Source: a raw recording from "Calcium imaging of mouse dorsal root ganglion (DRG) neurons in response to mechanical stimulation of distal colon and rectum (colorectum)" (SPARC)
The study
Colorectum, spinal nerves and DRGs (T12 to S1) are removed together and kept in warm Krebs solution. The colorectum is distended, sheared or perfused with chemicals while one whole DRG is filmed, to characterise colorectal afferents and map where they lie.

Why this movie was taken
It is one of many recordings, across mice, ganglia and stimuli, made to catalogue responses; nobody chose it for what it shows. It is the T13 DRG of a male mouse, 18.1 weeks, zymosan group. The stimulus, read from the file name, is fluid flow along the colorectal lining (mucosal shear); onset times are not recorded. VGLUT2 sensory neurons express GCaMP6f (brighter when calcium rises); only a small share serve the colon. Top: widefield fluorescence, reduced in size. Bottom: same field, aligned, each spot's rise over baseline relative to its surroundings (black none, white 6%), lightly smoothed; it hides field-wide changes, and movement, focus shifts or debris can light it up. Rings or crescents there are probably dust. 175 frames, one in 12 of 2100, over about 35 s (timing inferred from this mouse's other recordings); brief events can be missed. Scale unknown.

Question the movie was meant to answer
Does calcium change in any cells of this ganglion during the recording, and if so where, when and for how long?

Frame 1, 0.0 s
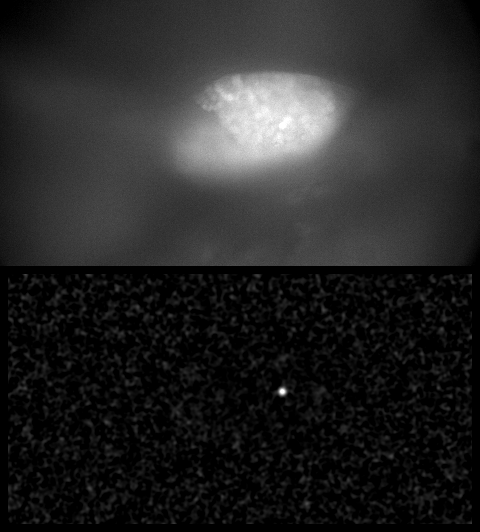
The T13 ganglion houses the cell bodies of sensory neurons whose peripheral axons run to body wall and viscera, and whose central axons run to the spinal cord. Here VGLUT2 neurons carry GCaMP6f, and their somata appear as a packed mosaic in the in-focus part of the ganglion, while the blurred flank probably lies deeper or curves away. When a colorectal ending is deformed, mechanically gated channels can depolarise it. Spikes travelling up the axon can invade the soma and open voltage-gated calcium channels, so GCaMP6f brightens, then fades as calcium is pumped out. Flow along the mucosa tests which few of these cells sense shear; zymosan is commonly used to inflame the colon and sensitise such afferents.

The ganglion is almost entirely quiet relative to baseline, except for one compact, soma-like spot within the mosaic, at or beside a cluster of bright cells. That neuron probably already has raised calcium, from ongoing firing or from a stimulus begun earlier; with onset unknown, one frame cannot separate these, nor exclude a focus shift or debris. The bright neighbours are not necessarily active, because resting brightness also reflects GCaMP6f expression and focus. A fall and later rise at this spot would support a calcium transient.

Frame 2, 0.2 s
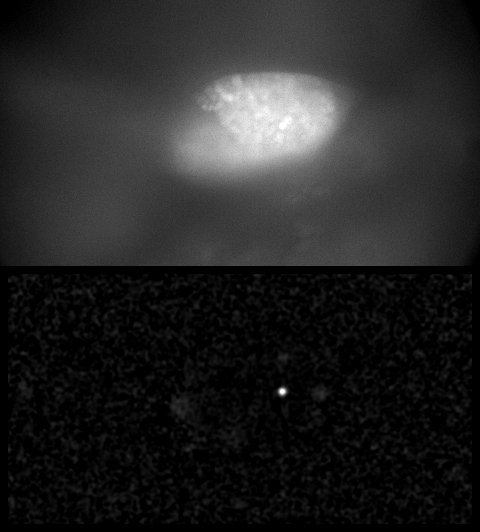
The one neuron beside the bright cluster still holds raised calcium: its compact signal stays in the same place and is about as strong after 0.2 s. The light smoothing over time could carry a brief flash into the next frame, so this says little about duration. Somatic calcium in DRG neurons usually clears over hundreds of milliseconds to seconds, so the signal could persist this long after a burst has ended, or be sustained by continued spiking. The display may also be saturated here, hiding a modest rise or fall.

No other neuron shows a convincing response. Very faint, diffuse patches stand out a little more at the end and lower edge of the blurred flank and in two places within the mosaic, but they are barely above the background flicker. Those on the flank are broader than a focused soma. The ganglion does not shift measurably between these frames, so they could be noise, a slight change of focus, or the first calcium entry in deep, out-of-focus cells.

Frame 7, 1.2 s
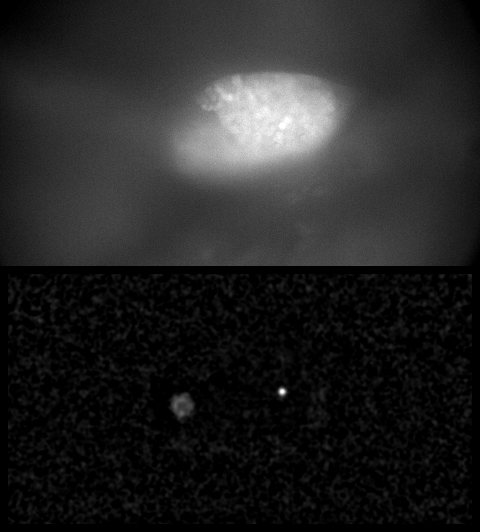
A second neuron, at the outer tip of the blurred flank, is probably raising its calcium. The faint patch there has sharpened into a compact disc and brightened in place, fastest until about 0.8 s and slowly since, to roughly 2% over baseline in its brightest parts. A climb lasting most of a second suits repeated spikes, each adding calcium before the last load is cleared. The disc is about four times as wide as the first neuron's signal, as expected of a soma far out of focus, which would also dilute its apparent rise. The tissue holds still while the disc brightens, which argues against sideways movement, although its slightly dim centre means dust is not excluded.

The first neuron keeps its signal at or near the display's ceiling for over a second, which makes the tail of one brief burst less likely and favours continued firing or a fixed artefact. The patch on the lower flank has faded; the two in the mosaic waver at well under 1%, too weak to call responses. Neither signal can yet be tied to shear.

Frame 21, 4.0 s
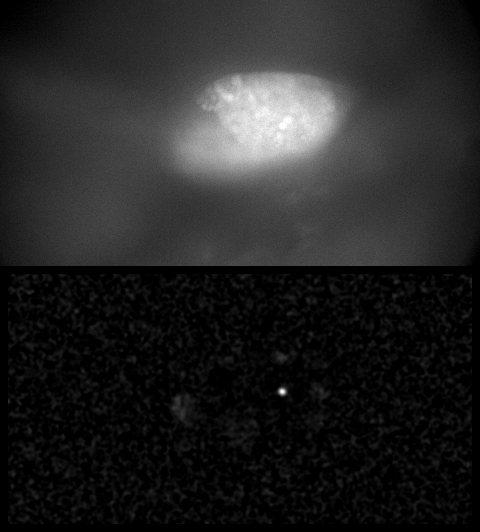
The second neuron, at the flank tip, seems to have held raised calcium until about 2.2 s and then begun to lose it. Its disc declines by roughly a fifth until about 3.6 s, then drops to about half its peak by 4.0 s and loses its crisp outline. A hold followed by a slow slide would mean calcium entry first balanced removal and then weakened, as when firing slows. The late drop, mostly within a few tenths of a second, is quick for clearance from a DRG soma, so an optical cause such as a focus change remains possible. The ganglion itself does not move sideways during the fall, which makes simple movement unlikely. Broad faint patches on the lower flank are clearer at 4.0 s and keep the focus question open.

The first neuron stays near the display's ceiling after four seconds, with at most a slight loss, so it is either firing tonically or a fixed artefact. A faint patch higher in the mosaic wavers up to about 1%, too weak to call a third responder.

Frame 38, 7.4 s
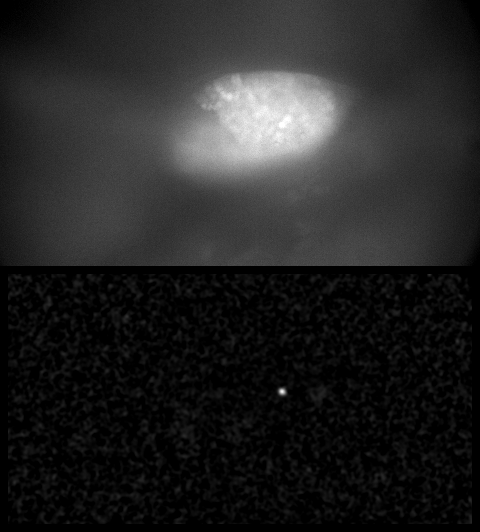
A neuron low in the bright cluster gives a brief calcium transient while the first neuron begins to lose some of its load. The new transient is compact, lasts from about 5.0 to 5.6 s, and reaches only about 1% in the smoothed display; a weaker one follows at the same spot near 7.1 s. Events this short suit one or a few spikes, cleared within about half a second. The earlier one comes before the tissue starts to move, so it is probably real.

The first neuron's signal is down by roughly 15% from the start and its bright area has shrunk. A fixed artefact would not do that, so firing that is slowly losing ground to clearance becomes more likely.

The flank-tip signal holds near half its peak until about 5.7 s, then is lost in the noise by 7 s. From about 6 s the whole ganglion makes small repeated jolts, about a tenth of a soma width. An excised preparation has no heartbeat or breathing, so these may mark the start of flow. The final loss overlaps them, so movement may have contributed to it, though not to the disc's earlier rise. A strongly defocused soma can look like a disc or ring, so its shape does not settle whether it is a cell or dust.

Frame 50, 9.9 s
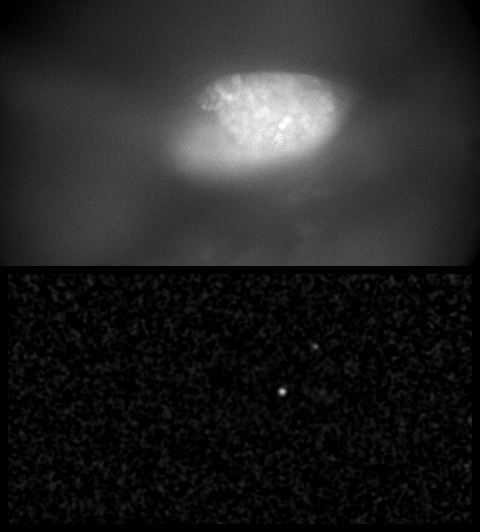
A neuron at the upper margin of the ganglion is probably raising its calcium. Its compact signal leaves the noise at about 7.6 s, climbs steadily in place, and reaches roughly 2% over baseline by 9.7 s. A two-second climb fits a slow or accelerating spike train, each spike adding calcium before the last load is removed. The start comes about a second and a half after the ganglion began its small jolts, so a response to flow is possible if those jolts mark it. Because the cell sits on the ganglion's edge, where a small shift changes brightness sharply, movement is not excluded. However, a moving edge should light up an arc rather than one spot, and the signal does not follow the jolts from frame to frame.

The first neuron dims further, mainly after 9.3 s, to about two-thirds of its starting signal. That suits slowing firing and slow calcium clearance. The flank tip stays silent, so whatever occurred there has not recurred.

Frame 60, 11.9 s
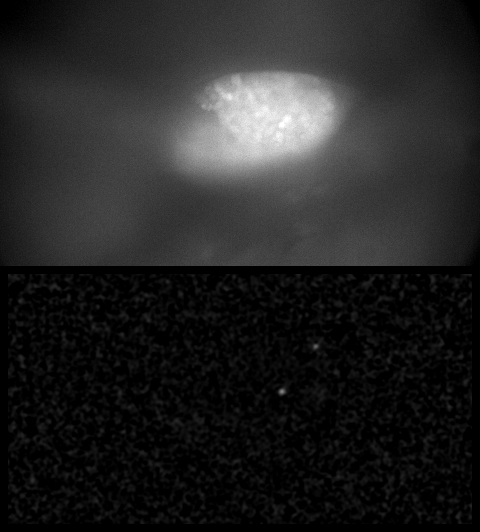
The first neuron is now clearly losing calcium. Its signal stays compact and in place but dims step by step from 9.9 to 11.9 s, to a little under half of its starting strength, and the matching bright cell in the mosaic also looks less intense. A fixed artefact is now very unlikely. GCaMP6f itself releases calcium faster than this, so the slow fall probably reflects the soma: firing that tapers off, or mitochondria returning stored calcium while membrane and ER pumps clear it.

The upper-margin neuron holds at about 2%, without a clear rise or fall, over the two seconds since it completed its climb. One cell falling while the other holds argues against a shared focus drift, though local movement at the margin is still possible while the ganglion keeps jolting. Their different timing also suggests independent firing rather than one common drive. No other neuron responds convincingly.

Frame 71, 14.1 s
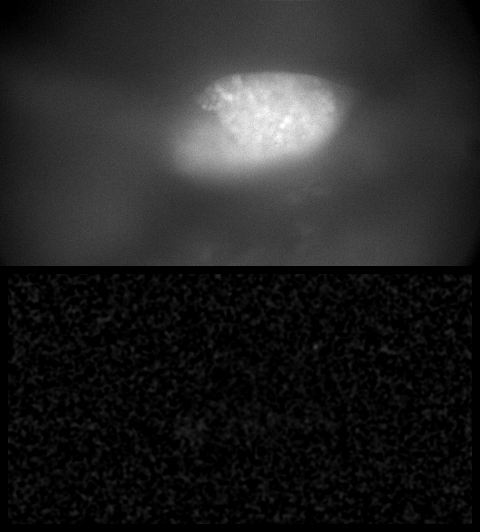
The first neuron has lost most of its extra calcium: its signal pauses near 2.5% until about 12.5 s, then falls in place to the display's baseline by 14.1 s. The soma still stands out from its surroundings in the fluorescence image, so clearance may not be complete. Its elevation therefore lasted at least 13 s from the start of the movie, with an unseen onset. A load held that long and then lost over about five seconds fits prolonged firing that tapered, leaving pumps and exchangers to finish clearance. Pure clearance would usually slow smoothly, so the pause and late drop suggest that calcium entry was still falling in steps.

The upper-margin neuron stays near 2% until about 13 s, then falls to a little over half of that by 14.1 s and remains above the noise, so its firing has probably slowed rather than stopped. A broad, faint patch returns on the blurred flank from about 12.7 s, possibly a slight shift in focus. Such a shift could have hastened both late falls, although the first neuron began fading well before it.

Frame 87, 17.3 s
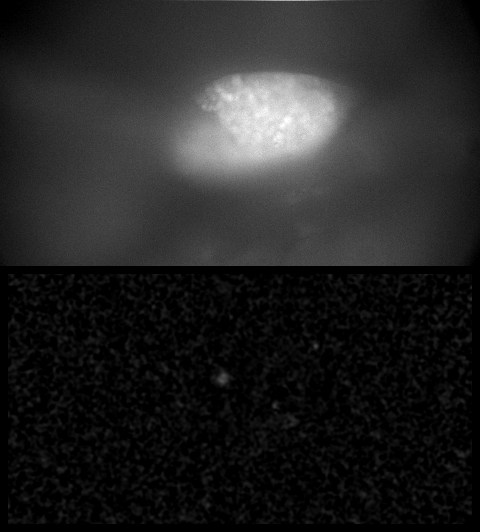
Two more neurons begin to take up calcium. At the mosaic's margin beside the blurred flank, a signal is no more than a hint at 15.7 s, reaches about 1.2% by 16.3 s, and holds near 1.4% through 17.3 s. It is nearly twice as wide as a focused soma, as expected of a cell somewhat out of focus. A rise within about half a second, then a hold, fits a short spike train loading the soma, with continued entry or slow clearance maintaining the level. It lies on a focus boundary, but it does not follow the ganglion's jolts from frame to frame, so movement alone explains it poorly.

The lower-cluster neuron that flickered near 5 s also rises, from a trace to about 1% at 16.1–16.5 s, and stays there, so low-rate firing has probably resumed. Its neighbour, the first neuron, goes on dimming in the fluorescence image, so it was still clearing calcium after its signal met the display's baseline.

The upper-margin neuron persists at about 1–1.5%, dipping briefly at 16.3 s, probably topped up by sparse firing. These staggered onsets suggest separate firing, but cannot show which cells sense shear.

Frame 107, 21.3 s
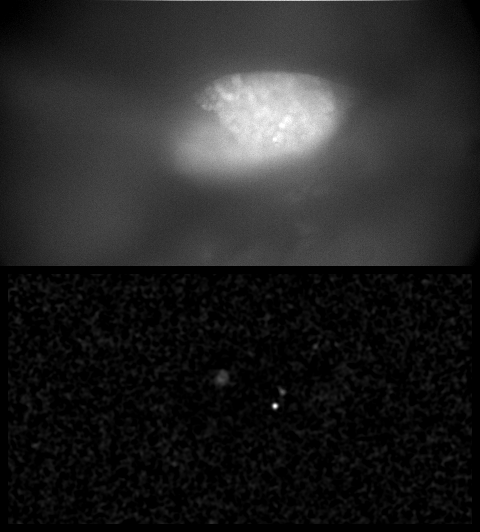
The lower-cluster neuron is loading calcium strongly. It is a different soma from the first neuron and lies just below it. Its signal climbs from about 1% to 2.5% at 18.2 s, sinks to about 1.2% at 19.3 s, then rises to near the ceiling by 21.1 s, and the matching cell in the mosaic brightens. A first peak, a lapse and a two-second climb fit a short burst followed by a longer, faster train, with entry outpacing clearance.

The first neuron dims until about 19 s, when its soma hardly stands out from its surroundings. From about 20.6 s it rises again, to about 2% by 21.3 s, so it probably resumes firing while its neighbour is still near its peak.

The flank-boundary neuron fades from 18.7 s, nearly vanishes at 19.9 s and returns by 21.3 s. Renewed firing could do this, but its position on a focus boundary keeps slight movement possible. The upper-margin neuron holds near 1.2%. Separate courses in several cells make one shared drive unlikely.

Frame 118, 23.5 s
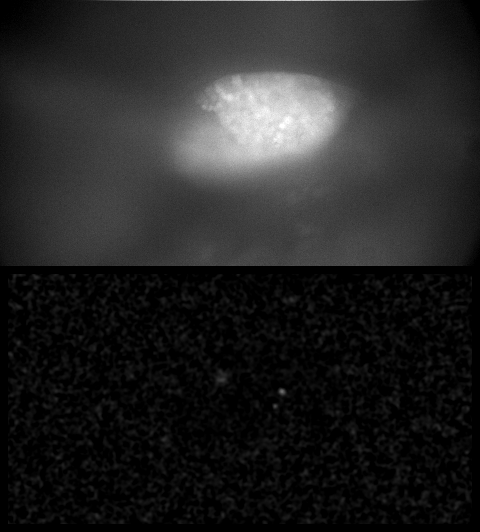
The lower-cluster neuron has stopped loading calcium and is clearing it, while the first neuron, just above, becomes active again. The lower cell's signal falls to about half by 22.1 s and to about 1.2% by 22.7 s, then holds that level through 23.5 s. The fast fall is what pumps and exchangers produce once firing stops or slows abruptly, unlike the first neuron's slow decline before 14 s; the steady tail may be sparse firing or calcium returning from stores.

The first neuron grows to about 3.5% by 22.1 s, holds for about a second, and dims to 2% by 23.5 s, suggesting a short train. Opposite changes in neighbouring somata, each at its own fixed position, argue against a shared focus drift or sideways shift. They may be separately driven afferents. Colonic inflammation is known to strengthen gap-junction coupling between the satellite glia of neighbouring DRG neurons (PMC4602093), but this sequence alone cannot show that.

The upper-margin neuron finally sinks into the noise at about 22 s, so its elevation lasted some 14 s. The flank-boundary signal peaks near 22.3 s and weakens by 23.5 s.

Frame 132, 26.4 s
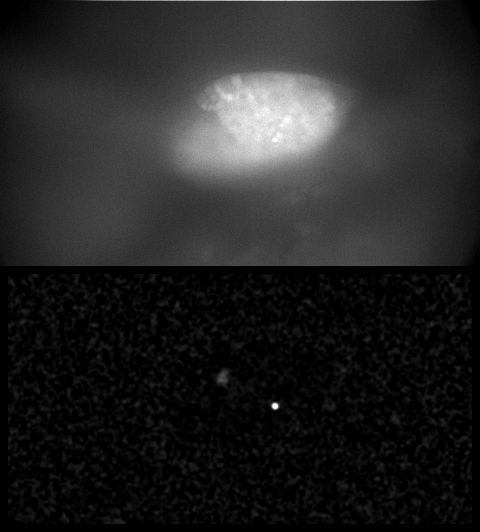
The lower-cluster neuron is loading calcium again after a lull of little more than a second. From its residual level its signal climbs in place through 23.9 and 24.5 s, steepens by 24.9 s and reaches the 6% ceiling around 25.3 s at its centre, staying there through 26.4 s. The matching soma in the mosaic also brightens. A rise over more than a second suggests an accelerating spike train rather than one spike; saturation hides whether calcium is still climbing. Repeated bouts could reflect pulsatile shear, spontaneous bursting or sensitisation by zymosan, which this recording cannot separate.

The first neuron clears its load, falling from about 2% to noise by 24.7 s, so this bout lasted roughly four seconds. Its fluorescence falls in the unprocessed image too, so the loss is not just background subtraction beside a bright cell. It cleared over about a second and a half, faster than after its long activity at the start. The two cells' opposite courses give no support to simple excitatory coupling.

The flank-boundary signal strengthens from about 0.9% to 1.4%, still unevenly.

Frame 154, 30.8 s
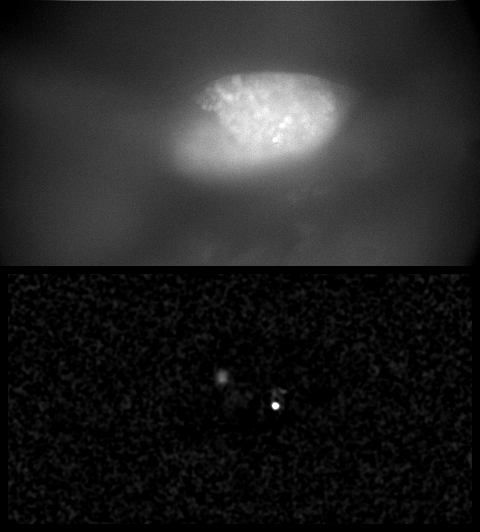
The lower-cluster neuron is sustaining its calcium load: its signal stays at the 6% ceiling through 30.8 s, more than five seconds after reaching it. Its bright area widens slightly, so calcium may still be rising, or at least firing keeps pace with clearance. This hold is much longer than the same cell's brief peak near 21 s.

Just above it, a faint trace appears at about 28.5 s and holds near 1%, and from about 30.2 s a second one appears beside it, where the first neuron lies, also reaching about 1%. The first neuron is therefore probably becoming active again. The other trace lies directly above the lower cell and beside the first neuron, and may be a third soma of the cluster. Its onset follows within about a second of the ganglion's jolts ending, near 27.5 s, so slight settling of the tissue beside bright cells is not excluded. The end of the jolts may mark the end of flow; if so, the lower-cluster cell's activity outlasts it.

The flank-boundary signal strengthens gradually to about 2% and rounds into a smoother disc while the tissue is still, which favours a blurred soma accumulating calcium. The upper-margin neuron shows no return.

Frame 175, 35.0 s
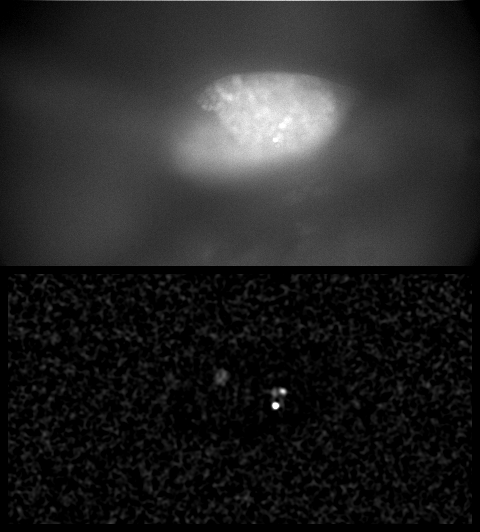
The first neuron is loading calcium strongly again, alongside the lower-cluster neuron already active. Its signal climbs from about 1.3% at 30.8 s to 4.3% by 32 s and holds near 5% from about 33 s to the end, at the site where it was active at the start and near 22 s. A rise over one to two seconds and then a hold suits a sustained spike train. The ganglion is still and the matching soma brightens too, so tissue shift or scattered light explains this poorly, though slightly sharper focus may add to it.

The spot directly above the lower cell also strengthens, to about 2.5% by 34 s. It is probably a third soma of the cluster, although light from its two bright neighbours could contribute.

The lower-cluster neuron stays at the ceiling, so this bout has lasted nearly ten seconds and outlives the recording. The flank-boundary signal peaks at about 31.4 s and weakens to about 1.6%, as a blurred soma clearing calcium would. Overall, few somata were convincingly active, in staggered bouts, and without a recorded onset none can be firmly tied to shear.

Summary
DRG neurons send one axon to the periphery and one to the spinal cord. Spikes that invade the soma open voltage-gated calcium channels, and GCaMP6f brightens until pumps, exchangers and mitochondria clear the load. Most of this ganglion stayed quiet.

Two neighbouring neurons of the lower bright cluster carried most of the activity. Cell A was raised from the first frame, lost ground slowly from about 6 s and faster from about 9 s, met the display's baseline by about 14 s, and kept dimming until about 19 s. It had a four-second bout at about 20.7–24.7 s and rose again from about 30 s to the end. Cell B gave a brief transient near 5 s and perhaps another near 7 s, held about 1% from 16 s, peaked at 18.2 and 21.1 s, dropped by 22.7 s, then rose from 23.7 s to the display ceiling, where it stayed from about 25.3 s. Prolonged firing probably drove the long holds. The ganglion jolted slightly, by about a tenth of a soma width, from about 6 to 27.5 s. This may mark the flow, but similar jolts occur in a probable distension recording of this ganglion and none occur in another mouse's shear recording.

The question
Yes, calcium changes, convincingly in two neighbouring somata. Cell A is active at 0–14 s (onset unseen, with a tail to about 19 s), 20.7–24.7 s and 30–35 s; cell B briefly at 5 s, then at 16–22.5 s with a low tail, and 23.7–35 s. An upper-margin neuron is probable (7.6 to about 22 s, about 2% and then about 1.3%); a weaker signal at nearly the same place follows the start of the jolts in a second shear recording of this ganglion. A third soma beside A is possible (28.5–35 s). The flank-boundary signal (15.7–35 s, uneven) is probably a blurred neuron. The flank-tip signal (0–6.8 s) rose while the tissue was still, so may be a deep neuron, but its abrupt falls leave an optical cause open. The movie answers where and when clearly for two cells and partly for the rest. It cannot show whether shear caused the activity.

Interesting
1. The two convincing cells are close neighbours. A's second bout peaked as B fell and ended as B rose, yet both were active after 31 s. They could be afferents sharing a target, cells influenced through coupled satellite glia (coupling that colonic inflammation strengthens, PMC4602093), or neighbours by chance. Confidence in the sequence is fairly high, in any link low. Repeated trials, colonic retrograde tracing and gap-junction blockers would help.

2. A and B fired in repeated bouts of unequal length. A was active before the jolts began, and both were active after they ended, so flow alone is a poor explanation if the jolts mark it. Ongoing firing, perhaps zymosan-related, is possible; spontaneous calcium transients are seen in DRG neurons of inflamed mice (PMC11017743). Neither cell lit up in a probable distension recording of the same ganglion at nearly the same focus. In lumbosacral ganglia, mucosal afferents answer shear but not distension (PMC6513768), but silence in one trial cannot classify them. Confidence in repeated bouts is high, in the cause low. Compare no-flow recordings, saline-treated mice and logged flow times.

3. Cell A cleared slowly after its long activity (five seconds or more) but in about a second and a half after its short bout, and B lost half its signal within a second after 21.3 s. The slow fall is therefore not a fixed property of cell A: its firing may have tapered, or a larger load may have engaged slower stores. In DRG neurons ER and membrane pumps dominate recovery, with mitochondria contributing after large loads (PMC6709205). Confidence is moderate, limited by saturation. Evoke matched spike trains while recording electrically, and inhibit mitochondrial uptake or pumps.

